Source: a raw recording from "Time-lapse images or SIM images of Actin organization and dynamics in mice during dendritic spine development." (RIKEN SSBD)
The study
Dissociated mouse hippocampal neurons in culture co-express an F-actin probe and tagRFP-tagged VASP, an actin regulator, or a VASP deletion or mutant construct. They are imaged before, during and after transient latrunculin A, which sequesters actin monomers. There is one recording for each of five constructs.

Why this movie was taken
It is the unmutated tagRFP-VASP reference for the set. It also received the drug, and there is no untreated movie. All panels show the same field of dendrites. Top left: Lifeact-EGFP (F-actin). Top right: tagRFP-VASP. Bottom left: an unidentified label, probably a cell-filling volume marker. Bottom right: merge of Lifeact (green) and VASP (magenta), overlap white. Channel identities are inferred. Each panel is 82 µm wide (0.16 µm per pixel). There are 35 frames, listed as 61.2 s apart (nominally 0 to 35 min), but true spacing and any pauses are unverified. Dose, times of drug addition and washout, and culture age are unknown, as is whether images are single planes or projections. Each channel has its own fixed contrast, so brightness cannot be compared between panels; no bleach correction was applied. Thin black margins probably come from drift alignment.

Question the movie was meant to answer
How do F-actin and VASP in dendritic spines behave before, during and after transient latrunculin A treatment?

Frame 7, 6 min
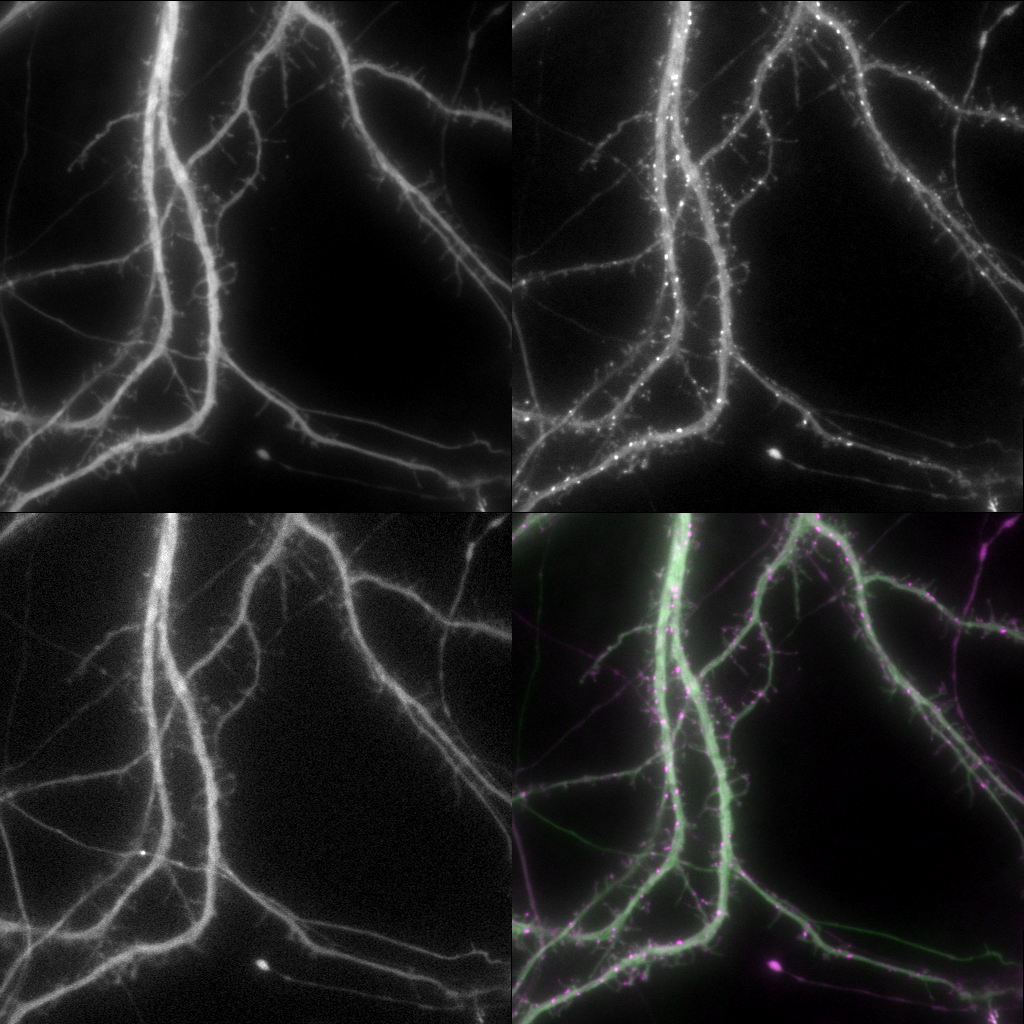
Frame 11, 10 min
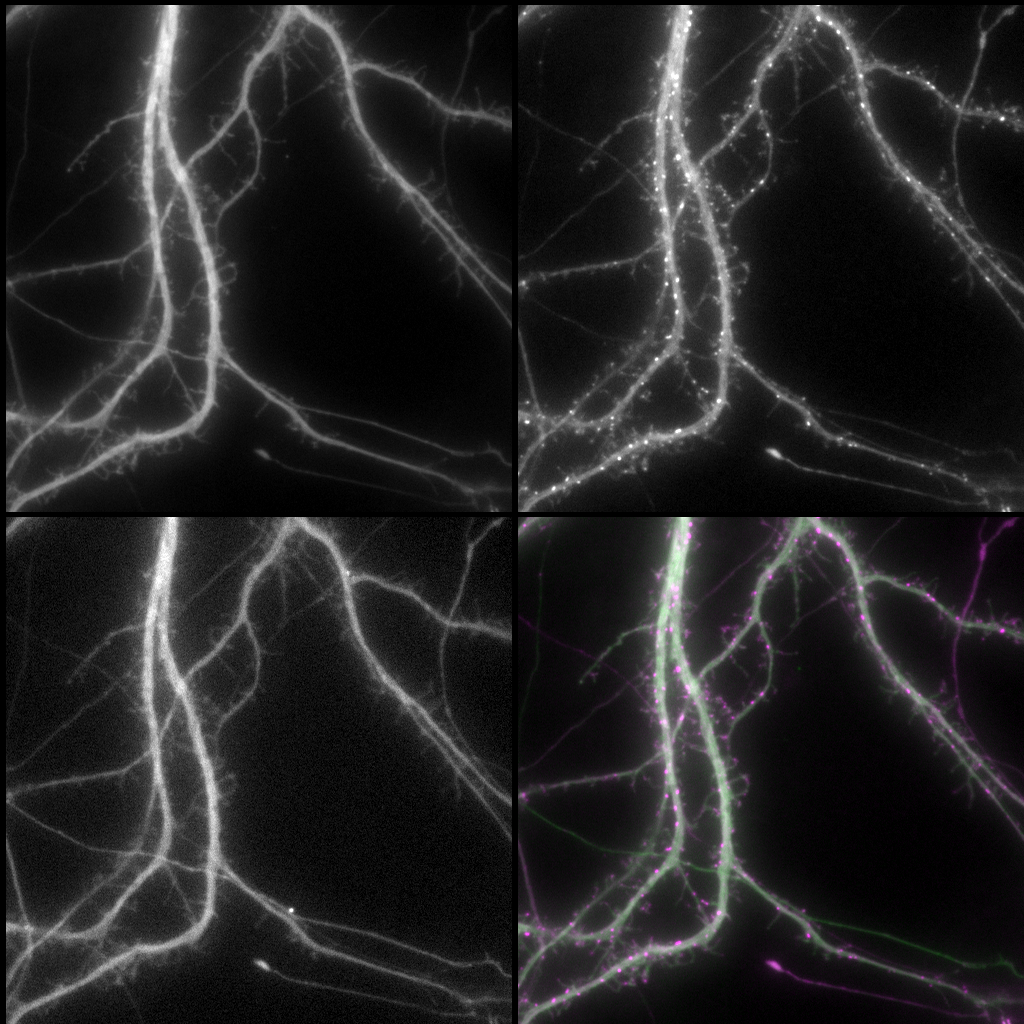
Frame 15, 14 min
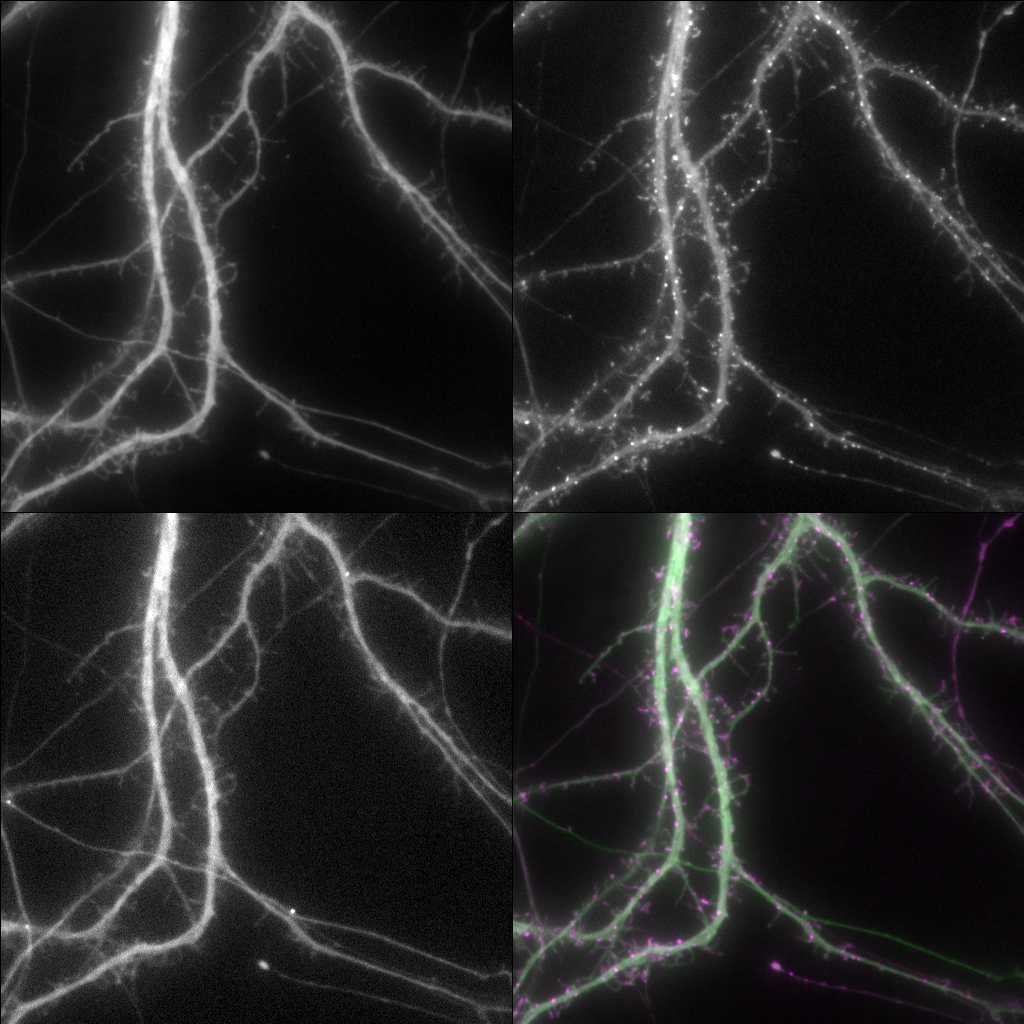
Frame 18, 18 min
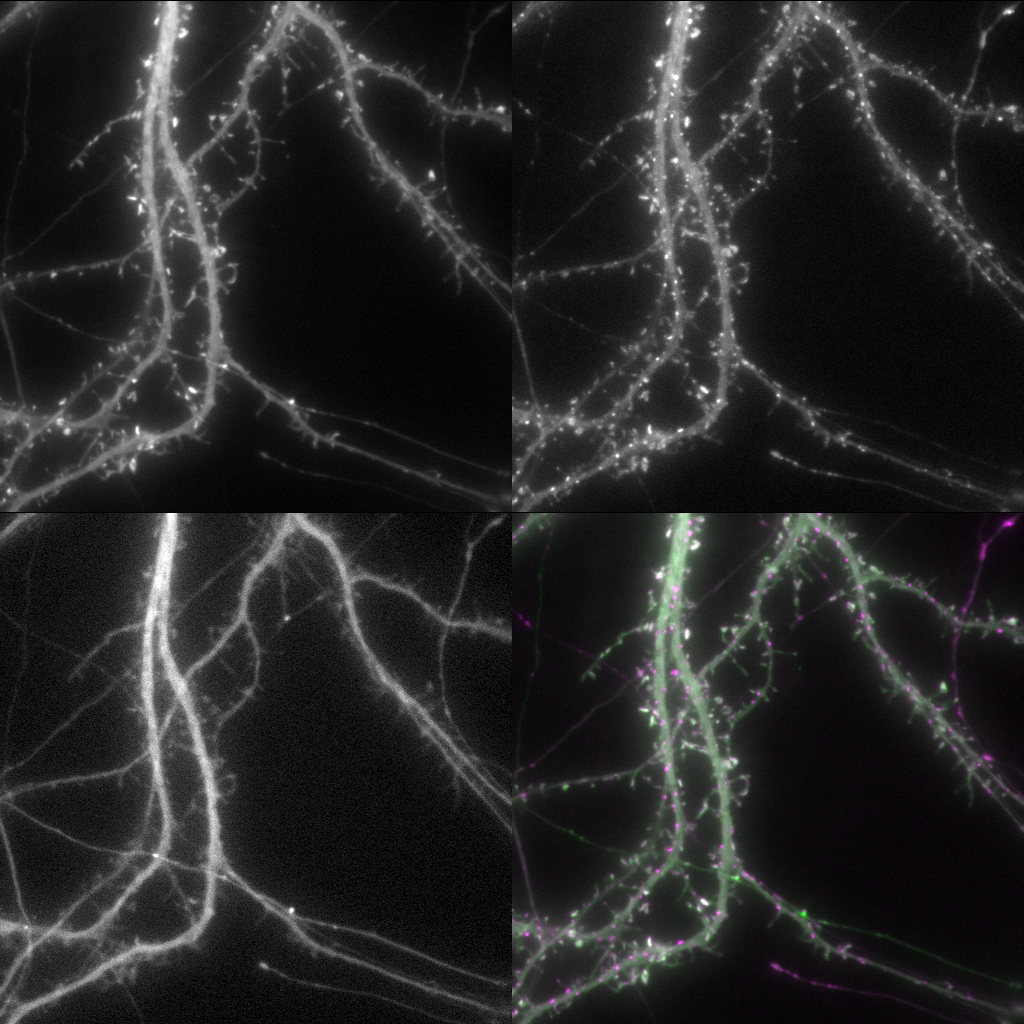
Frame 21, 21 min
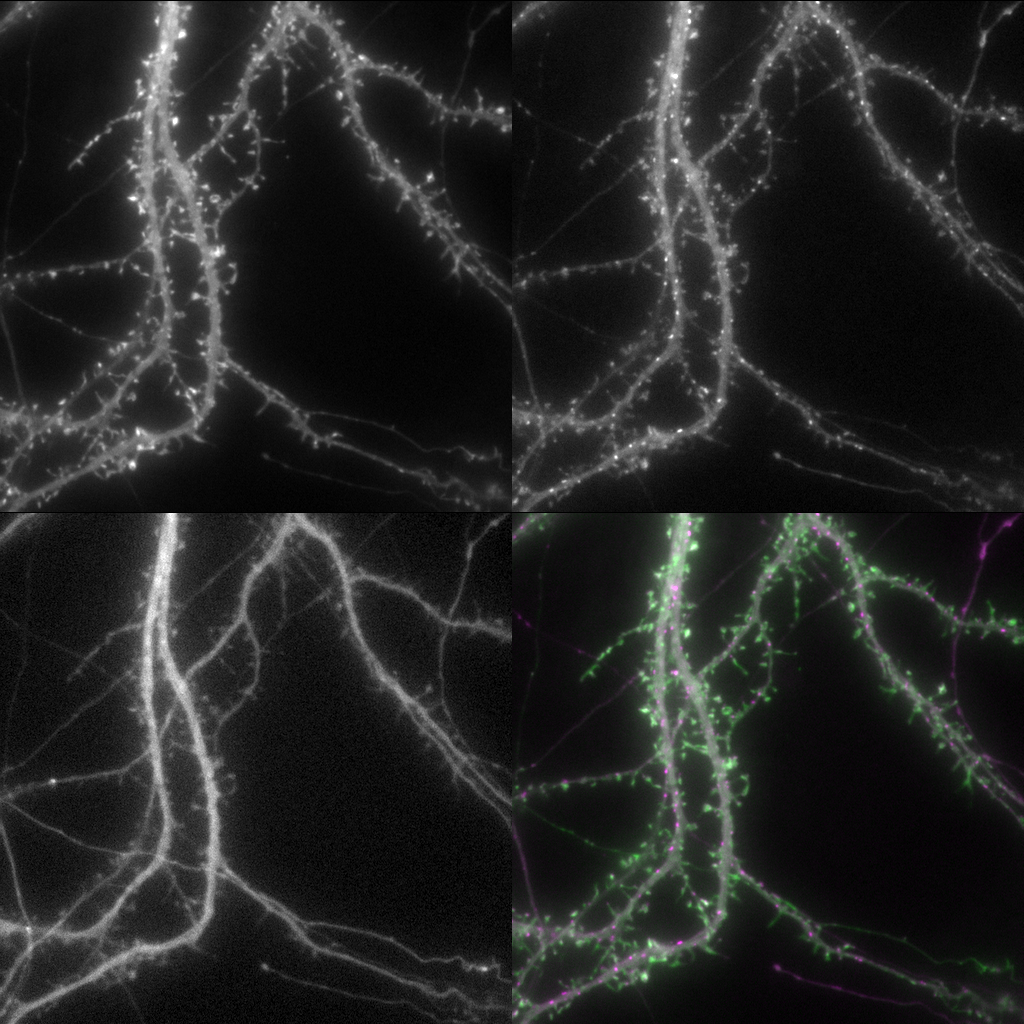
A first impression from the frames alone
VASP re-enriches in protrusions minutes before Lifeact shows F-actin returning. From about 12 to 16 min, VASP spots and short rods in protrusions become steadily clearer while Lifeact still resembles the probable volume marker. Lifeact concentrates in heads only at 16 to 18 min. A barbed-end elongation factor that only followed bulk F-actin should rise with it. VASP may instead load onto membrane or scaffold sites, or onto sparse new barbed ends, and so mark where assembly will restart. A probe explanation is serious: Lifeact is known to bind monomeric actin as well as filaments, so a large pool of latrunculin-bound monomer could hold Lifeact back and create a false lag. The order is seen; priming is inference.

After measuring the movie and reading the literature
VASP refills spines before Lifeact shows actin returning
In one recorded neuron recovering from an actin-blocking drug, the actin-building protein VASP gathered again in dendritic spines about two minutes before the usual actin probe did; single recordings of altered VASP versions hint, but do not prove, that its actin-binding half is what brings it there early.

The cause of the order is untested: there is no second actin probe, no barbed-end label and one neuron per construct. What follows separates what is seen from what is inferred.

Latrunculin A strips spines of filamentous actin; here Lifeact in protrusions falls to the level of the volume marker by about frame 5. A jolt or background step at frame 11 in all five movies suggests the solution was changed then.

Seen: from about frame 12, VASP climbs in the WT neuron's protrusions while Lifeact barely moves. Across 202 protrusions chosen on Lifeact, VASP has regained 61% of its rise at frame 16 and Lifeact 6%. Half-rise differs by 1.97 frames (1.81-2.14), and VASP is first in 95% of 138 well-resolved protrusions, though by more than a frame in only 71%. Three regions agree and displaced sites are flat. One image per channel and no time averaging make a processing origin unlikely. The order is real in this one movie; no second WT movie exists.

Volume at these sites returns with Lifeact, which argues that Lifeact is not simply blind. But at 454 sites chosen on VASP, channel 3 rises before Lifeact, so early volume or bleed-through is not excluded and filaments unseen by Lifeact remain a serious rival.

Inferred: both neurons with an intact EVH2/GAB region show a lead (WT 1.97 frames, dEVH1 1.11 with a wide interval of 0.78-5.27), and none of three without it leads by a frame at half-rise (GAB 0.29, dEVH2 -0.62, GAB dCOCO -0.22). This favours actin-dependent recruitment over EVH1 docking as the sole cause. Against it: the GAB mutant still leads by 0.73 frame at 20% rise; in dEVH1 more sites show early Lifeact (63%) than early VASP (54%) above noise, despite mean rises of 9% and 46%; and neurons recover at different times. VASP following hidden filaments through EVH2 would look the same.

Priming, meaning VASP starts regrowth, is not tested. Lifeact returns in all four mutant movies (images), presumably with endogenous VASP present.

The source paper was not found and may report this. The nearest opened paper shows EVL enriching at dendritic filopodia tips seconds before protrusion, but needing EVH1 and not GAB, opposite to the pattern here. What is left as new is the minutes-long order during recovery from latrunculin, in one neuron.

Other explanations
(a) Lifeact held back by monomer, with filaments growing unseen from frame 12: about 30%, may act with the favoured account. For: high Lifeact affinity for G-actin (PMC7717565); abrupt field-wide Lifeact return; early channel-3 rise at VASP-chosen sites. Against: at Lifeact-chosen sites volume returns with Lifeact, though bleed-through into the unidentified channel 3 is not excluded. The mutants do not decide this: VASP following hidden F-actin through EVH2 predicts the same pattern.
(b) EVH1 docking on membrane or scaffold: as sole cause about 7%. Against: dEVH1 leads, EVH1-intact dEVH2 does not. EVH1 may amplify: WT enrichment reaches 2.0, dEVH1 1.3.
(c) Neuron-to-neuron, expression or drug-recovery differences make the domain pattern: about 15%; the WT order would stand.
(d) Imaging or processing artefact makes the WT order: about 3%. Each frame is one image per channel, no time averaging was applied, site averages are backed by single-site lags, and displaced sites are flat. Whether source images are single planes or projections is unknown; a shared projection or focus shift would affect the three channels alike, and channel 3 does not follow VASP at Lifeact-chosen sites. Fixed contrast and the assumed gamma can shift the lag length, hardly the order. Frame times are nominal, so minutes are less certain than order.

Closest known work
Nearest opened: PMC9998662: EVL, a VASP relative, enriches at dendritic filopodia tips 5-10 s before protrusion, needs EVH1, and keeps tip enrichment without GAB. Same: an Ena/VASP protein precedes activity in dendritic protrusions. Differs: seconds, motility, no latrunculin recovery, and opposite domain dependence, which also counts against the EVH2/GAB reading. Left as new: VASP ahead of Lifeact by about two minutes in spines refilling after latrunculin, in one neuron.
PMC4543927 (opened, passages): Lamellipodin leading-edge localisation needs free barbed ends; not neurons, no washout order.
PMC8352590 (opened, passages): VASP-dependent polymerisation recruits a myosin in Dictyostelium; washout used only to make actin waves.
PMC7717565 (opened): Lifeact affinity for G-actin; supports rival a.
PMC6397297 (opened): Lifeact reduces latrunculin-induced depolymerisation; probe caution.
PMC3003327 (not opened; title): VASP requires monomeric actin for barbed-end association.
PMC2975224 (tried, not in the open collection): not seen.

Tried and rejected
Whole-field spottiness gave the WT order but was diluted by persistent shaft puncta; replaced by Lifeact-chosen protrusions. VASP-chosen sites (454) gave a similar lag (median 1.94 frames in 284) but include other sites and show early channel-3 rise; reported, not used as headline. Washout at frame 16-17, where out-of-focus debris appears, would mean VASP rises during drug; judged less likely because all five movies step at frame 11, but no timestamps prove it. The roughly 7-frame 20% lag in dEVH1 is not headlined: it depends on a two-phase curve, as the wide half-rise interval shows. A check returned nothing and was rerun as a check. Truncated outputs needed here were recomputed; the persistent-puncta control in a check was cut and is not used. No further test was run for this revision.

